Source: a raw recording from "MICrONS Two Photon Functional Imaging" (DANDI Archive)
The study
Excitatory neurons in about a cubic millimetre of one male mouse's visual cortex (P75-81), where primary visual cortex meets three higher visual areas, were imaged over several days with a two-photon mesoscope. The same tissue was later reconstructed by electron microscopy, to relate visual responses to synaptic wiring.

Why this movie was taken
It is one excerpt of many scans covering the volume, not chosen for any event. The mouse is awake, head-fixed on a treadmill, with stimuli in its left visual field. Excitatory neurons express GCaMP6 (brighter as calcium rises with firing). Single greyscale panel, one plane 405 µm deep, 1100 x 620 µm, 2.5 µm pixels; 188 frames over 59.38 s (about 0.32 s apart). Screen: 3D scene to 3.7 s; film excerpt 3.8-13.8 s; sports videos 13.9-23.9, 24.0-33.9 and 34.0-44.0 s; 3D scene 44.1-54.1 s; sports video from 54.2 s. Treadmill speed is about zero throughout; pupil radius goes from 22 to 70 camera pixels by 18-21 s, to 26 at 36-39 s, 41 at 42-45 s and 18 at the end. Two raw frames are averaged per frame, with light smoothing and fixed contrast; motion and bleaching are uncorrected, and orientation may be rotated or mirrored. Area borders are not marked.

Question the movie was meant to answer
Which cells in this plane change brightness, when, and does this relate to the stimuli or pupil size?

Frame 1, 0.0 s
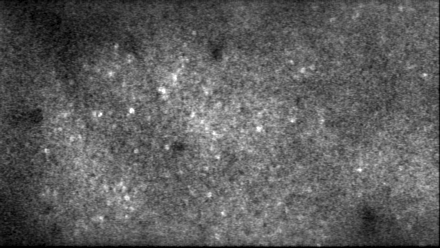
Excitatory neurons of visual cortex fill this plane, which at 405 µm probably lies in upper layer 5 or near its border with layer 4; companion experiments in other mice assigned layer 4 to about 325 µm and layer 5 to about 400 µm [PMC11981947]. Such cells combine input from the layers above with thalamic drive, shaped by recurrent excitation and inhibition. When a neuron fires, voltage-gated channels admit calcium, which GCaMP6 binds and reports as brighter fluorescence. The rise takes a few hundred milliseconds at most and the decay a second or more, longest for the GCaMP6s variant this mouse carries [PMC11981947, PMC8060029], so each frame sums recent spikes rather than showing single ones. The experiment asks how these cells respond as scenes and films change, and how much of their activity follows arousal, for which pupil size is a proxy.

At the start a 3D scene is playing, and the mouse is still with a small pupil, suggesting quiet wakefulness. Only a few dozen somata stand out, including a close pair and several bright neighbours in the close-up, while most cells merge into a grainy haze of dendrites, axons and out-of-focus cells. That fits sparse cortical firing, but one frame cannot separate a recently active neuron from one with high resting indicator. The dark patches are probably blood vessels crossing the plane, which lack indicator and absorb light; broader dimness toward some edges may be optical or shadows of surface vessels rather than quiet tissue.

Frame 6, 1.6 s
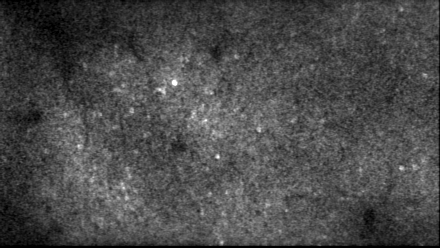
Different neurons take over the activity while the population as a whole quietens. One soma in the brightest neighbourhood lights up by 0.3 s and stays bright to 1.6 s. That outlasts the calcium from a single spike, so it probably keeps firing in bursts. A second soma, deeper in the bright central patch, peaks around 0.6 s and then starts to dim, and a third, far from both, brightens only near 1.0 s. Meanwhile the close pair and an isolated neighbour fade, so their initial brightness was at least partly recent firing that calcium pumps are now clearing.

After about 1.0 s the haze also dims across much of the plane. Because it pools calcium from many axons and dendrites, this suggests a shared drop in network drive. Such slow, synchronous fluctuations are known in quiet mice with small pupils, but a scene change could do the same. The dark vessels hold their places, arguing against sideways motion, though a slight depth shift remains possible.

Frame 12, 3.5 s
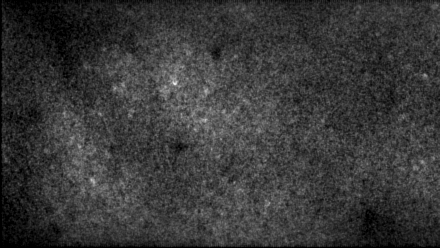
The network keeps quietening, and the neuron that dominated the last interval stops firing strongly. Its soma fades steadily from 1.6 s as pumps and exchangers clear calcium, leaving a ring by 2.9 s and a crescent by 3.5 s. GCaMP is usually excluded from the nucleus, so the ring probably marks cytoplasm around a dark nucleus, hidden earlier by clipped brightness. The isolated neuron below it loses most of its signal by about 2.5 s, as expected if its spikes had already ended.

Activity does not stop everywhere: a soma in the bright patch at the lower left switches on by 2.2 s and is still visible at 3.5 s, so it probably fired more than once while the others fell silent.

The haze continues to dim across the plane. This precedes the film's onset at 3.8 s, so that switch cannot be the cause; falling network drive or changing content within the 3D scene could be. Some vessel outlines vary in clarity, so a small depth shift may contribute.

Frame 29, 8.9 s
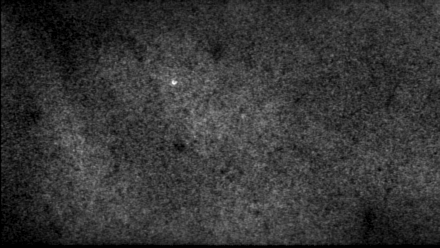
The network reaches its quietest state so far, and then one neuron starts firing again. The soma at the lower left and a few cells near the right edge are still visible at 4.4 s but have sunk into the haze by 5.4 s. Cells that vanish like this hold little resting fluorescence, so most of the somata that stood out at the start had probably fired recently rather than being rich in indicator.

The film begins at 3.8 s without any visible population response: the haze stays flat across the switch and no cell switches on. Sparse, selective coding may leave few cells in this plane driven by it, and weak responses would be lost in the noise. The pupil widens through this period, so growing arousal accompanies quiet here rather than recruitment.

The neuron that dominated earlier loses its signal by 5.4 s, returns faintly at 6.7 s, and brightens sharply between 7.9 and 8.9 s, probably from a new burst. Its neighbours stay dark and the vessels hold their places, so a depth shift is a less likely cause. Having been active during both the 3D scene and the film, it may prefer features common to both, or burst spontaneously.

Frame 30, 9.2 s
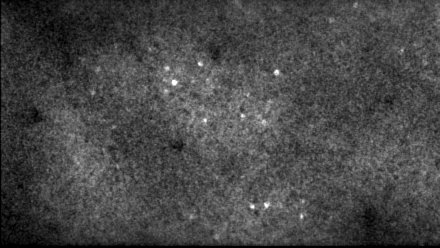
About a dozen neurons scattered across the plane brighten together within a single 0.3 s step, ending the quietest period so far. They include two adjacent somata near the lower edge, one right of the central bright patch, and several around the neuron that was already bursting. The haze of neurites brightens too, by over a third. Calcium entry during a burst is fast enough for this rise, so a shared excitatory input probably recruited cells in this plane. An abrupt change within the film could provide it, as could the widening pupil's arousal shift; the film's onset is over 5 s past.

Brain movement that brought other cells into focus is a weaker alternative. The tissue does not slide sideways, and the larger vessels lighten only as much as the brighter haze around them predicts, with no separate step in their darkness. The bursting soma's crescent becomes a full disc, which more calcium would explain. True transients should fade over about a second or more, whereas a brief movement should reverse abruptly.

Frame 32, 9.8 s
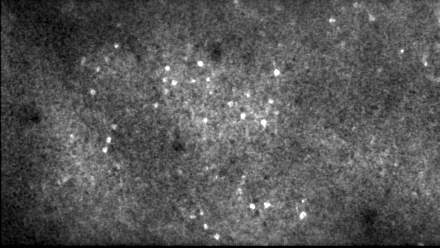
Recruitment spreads: the dozen active neurons become roughly forty within 0.6 s, and the neurite haze brightens with them. The rise is staggered. Cells in the central patch and one near the lower edge strengthen by 9.5 s, whereas a pair at the left and others along the lower edge become prominent only by 9.8 s. This probably reflects shared excitation, amplified by recurrent connections, reaching cells that differ in threshold and tuning.

Some somata now show short processes, probably proximal dendrites where backpropagating spikes open calcium channels.

The signal has not reversed as a brief movement would, the cells join at different moments, and the soma brightest at 9.2 s dims while close neighbours rise, so real firing is the likelier main cause. The film continues throughout, so its content or rising arousal could supply the drive; these frames cannot separate them.

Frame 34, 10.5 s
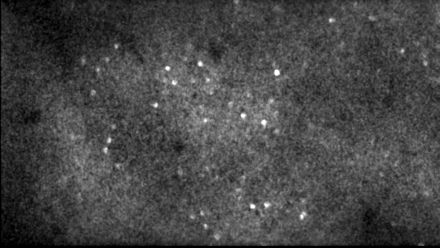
Shared drive weakens while most of the recruited neurons keep their calcium signal. By 10.5 s the neurite haze has lost about a quarter of its brightness, yet more than four in five of the cells recruited around 9.8 s still stand above it. The weaker members of the central patch dim first, and the left pair and the lowest soma at the lower edge are clearly dimmer by 10.5 s. Slow clearance of calcium, or continued firing at a lower rate, would keep somata bright after the input from many axons falls, so this does not show that the ensemble has stopped firing.

The brightest somata hold steady, so they probably fired more spikes or are still firing. One at the left margin of the central patch even brightens by 10.2 s, joining as others dim. The process above the brightest soma on the right fades while its soma does not, perhaps because thin dendrites clear calcium faster. Persistence in so many cells again favours firing over a brief movement.

Since the film continues, the drop in haze could reflect changed content, feedback inhibition, adaptation or synaptic depression; these frames cannot distinguish them.

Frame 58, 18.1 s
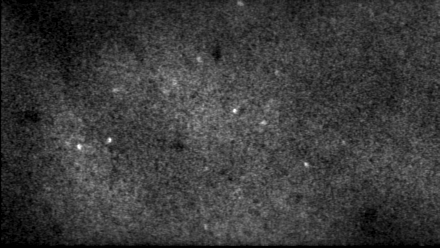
The film's ensemble thins, partly revives together with some new cells, and then falls largely silent. Two-thirds of the recruited group is still bright at 11.7 s but well under half by 12.7 s, when the haze also reaches its low. The haze then recovers from 13.0 s, about a second before the sports video starts at 13.9 s, so the switch did not trigger the revival. By 15.6 s some thirty somata are bright, and more than half of them belong to the earlier group; newcomers include a cell of the cluster above the lower edge and others in the central and left patches. Changing content or a spontaneous rise in drive could explain this mixture of persistence and turnover. The brightest soma on the right keeps most of its signal until about 15.9 s and fades after that.

By 16.8 s the lower cluster fades while others brighten. In the left pair, the upper cell now outshines its neighbour, so even adjacent neurons fire independently.

Fewer than ten strongly bright somata remain at 18.1 s, as the pupil approaches its widest. This argues against arousal simply raising activity here; adaptation, inhibition or changed content could quieten the cells.

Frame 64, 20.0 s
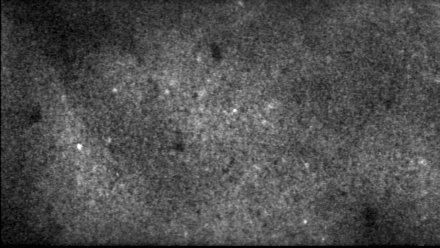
Sparse firing persists for most of this interval while network drive slowly recovers. The soma on the right that was bright at 18.1 s fades stepwise by 19.7 s, and the inner of the two bright left somata also dims, consistent with calcium clearance after their bursts end. The outer left soma stays bright throughout, and the central one until about 19.7 s. Calcium from a single spike would not last that long, so both probably kept firing. A cell left of the central patch brightens by 19.1-19.4 s, so turnover continues cell by cell.

The neurite haze rises gently from about 18.4 s and then more steeply at 20.0 s across much of the plane, when a soma near the lower edge appears abruptly. The same sports video is running and the pupil is near its widest, so changing content or arousal could supply the drive. A rise that begins over a second earlier fits growing input better than a single movement, although three of the vessels also fill in slightly at 20.0 s, so a small depth shift may add to the last step.

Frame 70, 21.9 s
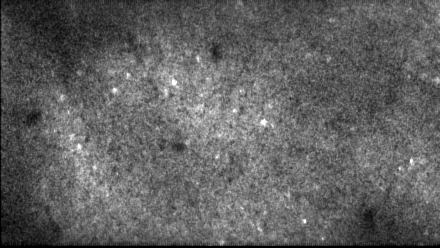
Network drive does rise, and it passes through a succession of neurons instead of one synchronous burst. At 20.3 s the soma near the lower edge brightens strongly, joined by one at the right of the central patch, a vertical pair within it and a cell at the lower left. The lower-edge soma and the pair then fade over about a second, as indicator decay predicts. This, with haze that stays raised, makes firing likelier than a brief depth shift as the main cause of the 20.0 s change.

Beside the fading soma at the right of the patch, a close neighbour rises from 21.3 s and dominates by 21.6 s, when another cell deeper in the patch also switches on. Such turnover between neighbours probably reflects different tuning to the running sports video, with the wide pupil perhaps marking higher gain. The lower-left cell loses nearly half its signal by 21.0 s and partly recovers at 21.3 s, perhaps from a second burst.

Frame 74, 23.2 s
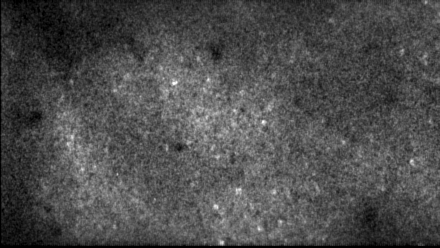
Firing reaches a group near the lower edge while the shared haze falls. A soma there first shows as a faint ring at 22.2 s and is strong by 22.5-22.9 s, with cytoplasmic GCaMP6 outlining its dark nucleus. A neighbour joins at 22.5 s and is brighter by 22.9 s, when several weaker cells nearby also become visible. This staggered recruitment over about 0.6 s suggests a local group sharing input, probably from changing content, since the same sports video is running.

Meanwhile, the soma dominant at the right of the central patch fades stepwise and the two left somata sink into the haze, as calcium clearance predicts. The central soma persists, dimmer. The haze loses about a quarter of its brightness between 22.5 and 23.2 s, but the number of active somata climbs until 22.9 s and only then slips back, so local firing and plane-wide drive part briefly. Neither adaptation nor declining arousal can be singled out as the reason for weaker shared drive. Vessels near the centre and upper left change in clarity, so a small depth shift may contribute, particularly to cells appearing beside the central vessel.

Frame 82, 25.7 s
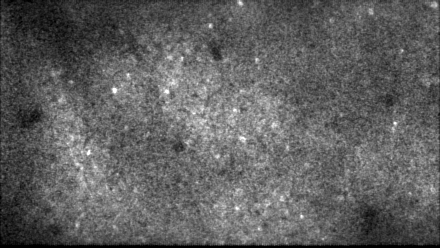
Firing shifts from the group near the lower edge to the central and left patches around the switch to a new sports video at 24.0 s. The ring-shaped lower-edge soma and its neighbours stay visible to about 24.8 s and then fade, as calcium clearance predicts. A soma left of the central patch and another in the left patch, both weak at 24.1 s, brighten sharply by 24.5 s and stay bright to 25.7 s, so they probably keep firing. In the central patch, the soma dominant at 23.2 s fades while a close neighbour takes over.

The timing suits visual drive from the new video, but a soma higher in the central patch was already bright at 23.5 s and both patches' haze was recovering, so spontaneous turnover or earlier content contributes. Only a minority of cells change, consistent with selective tuning.

By 25.7 s several somata near the upper and right edges also stand out, but vessel outlines change with them, so a depth shift may have exposed some.

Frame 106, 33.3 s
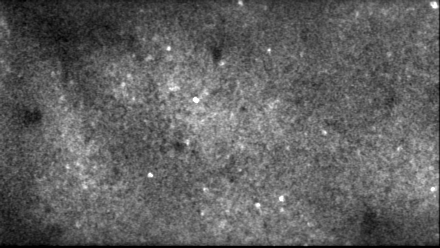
While one sports video keeps running, a brief group response gives way to sustained firing in a few neurons. By 27.0 s a vertical pair at the right of the central patch, two cells beside the central vessel and several near the lower and right edges are bright together. Most central members fade by 28.3-29.5 s as calcium clears and the haze dims, suggesting weaker shared drive.

A new set then builds up. A central soma absent at 29.5 s is bright from 30.5 s onward, and a lower-edge soma jumps up in the same step beside a neighbour that has stayed bright since 26.4 s. These signals outlast single-spike decay, so both lower-edge cells and the central one probably fire repeatedly, perhaps to lasting features of the video. A cell left of them, faint at 30.8 s, strengthens stepwise from 31.1 s and is bright by 33.0 s.

The haze climbs to a new high at 32.7 s while the pupil is narrowing towards its 36-39 s minimum, so falling arousal neither silences these cells nor lowers the shared drive. One cell beside the vessel returns at 31.8-32.1 s, but the vessel's outline changes too, so a depth shift may contribute there.

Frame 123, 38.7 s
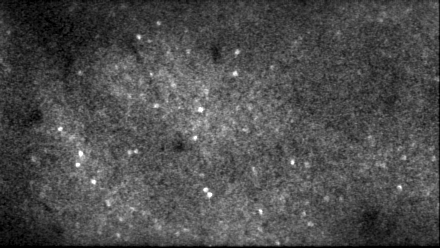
A new, unusually stable ensemble takes over within a fraction of a second of the switch to the next sports video at 34.0 s. Three left-patch somata, faint at 34.0 s, and one of a close pair near the lower edge brighten together by 34.3 s. A fourth left soma and one beside the central vessel follow by 34.9 s, then the pair's second cell and a neighbour just below the dominant central soma by 35.2 s. Only about one in eight of the ensemble was active just before the switch. Most remain bright at 38.7 s, which outlasts single-spike decay and suggests repeated firing, perhaps to lasting video features. The earlier cells drop out in turn: a lower-edge one and the cell left of it by about 35.6 s, the other lower-edge one and the central soma more slowly, by about 38 s. Two adjacent cells left of the central vessel join only from about 36.8 s, so recruitment continues.

The haze falls from about 38.4 s as the pupil stays narrow, consistent with weaker shared drive, but the left somata keep their height above it. Recruitment spread over more than two seconds is not what one lasting depth shift would produce, and the larger vessels show no step in darkness, so sustained firing is the likelier explanation.

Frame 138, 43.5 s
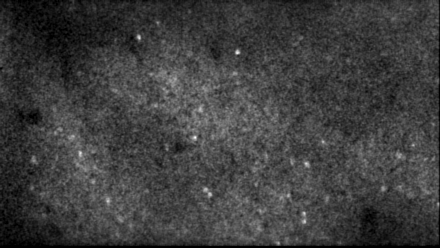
The stable ensemble breaks up cell by cell while the same sports video runs, probably because its members stop firing at different times. The dominant central soma and the uppermost left soma fade by 41.3 s. In the close pair near the lower edge, one cell dims by 40.3 s while its neighbour stays bright until about 41.0 s and then declines slowly. The two cells left of the central vessel are lost by 42.6 s, yet the soma on that vessel's other side persists throughout. This staggered loss, even between neighbours, is hard to explain by a shared depth shift. Adaptation or changing content could explain it.

The neurite haze swings widely meanwhile, sinking by 41.6 s and rising by more than half to 42.6 s, when a vertical pair near the lower edge brightens. The pupil is wider at 42-45 s than at 36-39 s, so rising arousal may add drive, but the haze drops again by 43.5 s, so the boost is not sustained. Two upper somata strengthen from 42.6 s and stay up as the haze falls, before the scene switch at 44.1 s.

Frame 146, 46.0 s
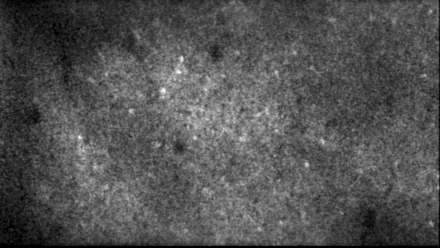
The population shifts from a few strongly active neurons to weaker, more widespread activity around the switch to a 3D scene at 44.1 s. The two upper somata and the adjacent pair below the central vessel already dim at 43.8 s, so their decline starts before the switch. The vertical pair near the lower edge is still visible then and fades over about a second, as calcium clearance predicts. The soma beside the central vessel, persistent until now, weakens from 44.5 s and is clearly dim by 45.7 s.

The neurite haze starts to rise at 44.5 s, within about 0.4 s of the switch, and by 45.1-45.7 s is almost half as bright again across the plane, while the number of active somata falls. This suggests input arriving on many axons, or modest firing in many cells, rather than strong output from a few. One soma right of the vessel brightens through 45.7 s, then three in the upper central patch become prominent together at 46.0 s, perhaps sharing input.

The timing suits drive from the new scene, with the moderately wide pupil perhaps adding gain, although one switch cannot separate that from a spontaneous swing like the one at 42.6 s.

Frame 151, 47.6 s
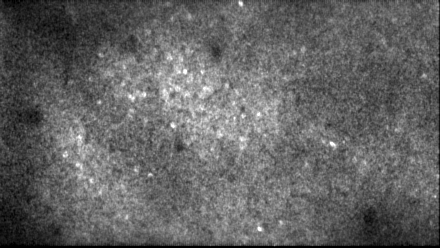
The weak, widespread activity builds into a stronger group response as the 3D scene continues. In the upper central patch, a neuron beside one of the three prominent somata lights up by 46.4 s and stays bright, while the three themselves fade over about a second, consistent with calcium clearance. By 46.7 s the neurite haze rises and a soma above the central vessel, one right of the patch and one near the lower edge are bright. An adjacent pair left of the patch follows at 47.0 s, an upper-edge soma at 47.3 s and more left-patch cells by 47.6 s.

This stepwise recruitment probably reflects shared input, amplified by recurrent excitation, reaching differently tuned cells. Beginning over 2 s after the scene switch, it fits changing scene content or internal drive better than an onset response. Most recruits stay bright, suggesting repeated firing, but the upper vessel elongates and the central one blurs, so a small depth shift may add cells.

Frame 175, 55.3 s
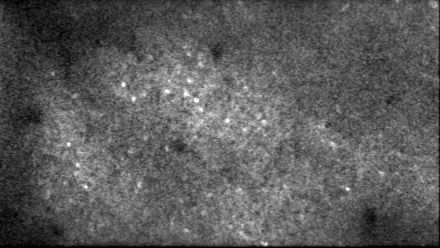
The group response to the 3D scene keeps changing membership, spreads most widely at 51-52 s, and then contracts to a smaller set of neurons. The upper-edge soma and most upper-patch cells fade by 48.9 s, as others in the central and left patches brighten. Between 49.2 and 49.9 s three somata in a column in the central patch light up, and by 51.4 s cells near the lower and right edges are bright too, probably sharing excitation. About fourteen of the cells now active, including two of the column, left-patch somata and the lower-edge pair, also fired in the stable ensemble of 35-39 s, nearly twice the overlap expected by chance. The same neurons can thus be regrouped under a sports video and a 3D scene, perhaps through strong mutual connections or shared features.

The column stays visible through 52.7 s, suggesting repeated firing. Its lower two cells then weaken while the top one persists to 55.3 s, so they stop separately, which a uniform depth shift would not readily explain. The haze peaks at 53.3 s and is already falling before the sports video begins at 54.2 s. A neighbour dominant by 54.0 s and two somata left of the patch also rose by then, at 53.3-54.0 s, so that video neither recruited them nor started the decline. Changing scene content or falling arousal, with the pupil narrowing, could explain the contraction.

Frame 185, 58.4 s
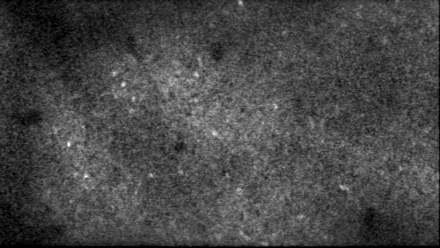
The population quietens further while the sports video continues, and the remaining firing passes between a few neurons. In the central patch, the soma dominant at 55.3 s dims from 56.2 s and is lost by 57.8 s, and the top cell of the column fades alongside it, as calcium clearance predicts after their bursts end. The neurite haze also falls, slowly from 56.5 s and most clearly between 58.1 and 58.4 s. With the pupil narrowing to its smallest, declining arousal is a plausible cause of this weaker shared drive, although adaptation or changing content could do the same.

Some cells still switch on: a third soma joins the two left of the central patch by 56.5-56.8 s, one at the patch's right margin appears by 57.5 s and stays, and two more central cells appear only at 58.4 s. One left-patch soma stays visible throughout, probably firing repeatedly. A small depth shift could have exposed the latest arrivals, but the vessels darken only as the dimmer haze predicts.

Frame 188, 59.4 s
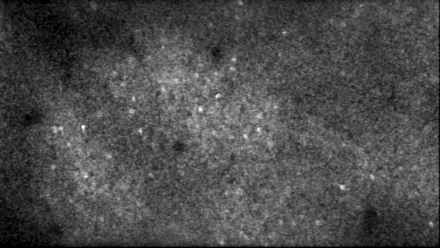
The quiet spell ends as a new group of neurons is recruited over about 0.7 s. A left-patch soma brightens first, at 58.7 s, while the brightest cell left of the central patch is already fading. By 59.1 s a soma at the lower right of the central patch, another far to its right and a weak pair beside the upper vessel follow. Two central somata light up only at 59.4 s, along with a close left-patch pair, as the neurite haze rises. This staggered spread suggests shared, recurrently amplified excitation.

It begins over 4 s after the video switch, with the pupil at its smallest, so neither an onset response nor high arousal explains it well; changing content or a spontaneous fluctuation of quiet wakefulness could. The upper vessel becomes more compact at 59.4 s, so a depth shift may add the latest cells. Pupil size has thus not simply set activity in this movie, and one pass cannot establish stimulus tuning.

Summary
Excitatory neurons in this plane of visual cortex fire sparsely, and shared input gathers small, changing groups of them. Spikes admit calcium, which GCaMP6 reports; pumps and exchangers then clear it over a second or so, so signals that last longer imply repeated firing.

Activity fell from 0 to about 5 s and stayed low as the pupil widened. A group of about forty cells then lit up within 0.6 s (9.2-9.8 s), thinned by 12.7 s and partly revived with new members by 15.6 s; fewer than ten cells were strongly bright at 18.1 s. Firing passed between neighbours and patches from 20 to 33 s. A steadier group formed from 34.3 s, held to 38.7 s and broke up cell by cell by 43.5 s. Haze rose from 44.5 s, recruitment spread most widely at 51-52 s and re-used some of the 35-39 s cells, activity fell again, and new cells joined at 58.7-59.4 s.

Shared excitation amplified by recurrent connections, balanced by inhibition, probably explains these groups, but the movie shows neither directly. The tissue did not drift sideways, and vessel darkness mostly followed the haze, so depth shifts probably played a small part.

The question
The movie answers this partly. Which cells change, and when, is fairly clear: scattered somata at 0.0 s, a large group at 9.8 s, few at 18.1 s, and largely different sets at 43.5 and 59.4 s. The link to stimuli is only suggestive. The 34.0 s switch was followed within 0.3 s by new cells and the 44.1 s switch within 0.4 s by haze, but nothing happened at 3.8 s, recovery began before 13.9 s, decline began before 54.2 s, and the largest burst came over 5 s into the film. Across this and three sister movies, cells did not switch on consistently more often after switches than at other times. Pupil size did not simply set activity: the plane was quiet as the pupil widened and few cells fired at 18.1 s near its maximum, whereas cells were recruited at 59.4 s near its minimum. Arousal is known to depolarise and then hyperpolarise primary visual cortex [PMC5883328], so no simple rule is expected. Without repeats and full pupil traces, tuning and arousal cannot be separated.

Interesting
First, somata and haze usually rise and fall together but can part ways. At 10.5 s the haze had lost a quarter of its brightness while most recruited somata stayed bright; after 44.1 s it rose by almost half as the number of active somata fell. Axons from cells outside the plane may drive it. Confidence is moderate; imaging labelled axons would test it.

Second, the group at 34.3-38.7 s lasted unusually long, and about fourteen of its cells fired again at 50-53 s under a different scene, nearly twice chance overlap. They may be strongly interconnected or share preferred features. Confidence is moderate for the firing and low for the cause; repeated clips, focus checks and the electron-microscopy wiring would help.

Third, adjacent neurons often fired separately, as in the left pair at 16.8 s and the lower-edge pair at 40.3-41.9 s. They may receive different inputs. Confidence is moderate that they differ and low on why; repeated stimuli and the wiring could test it.

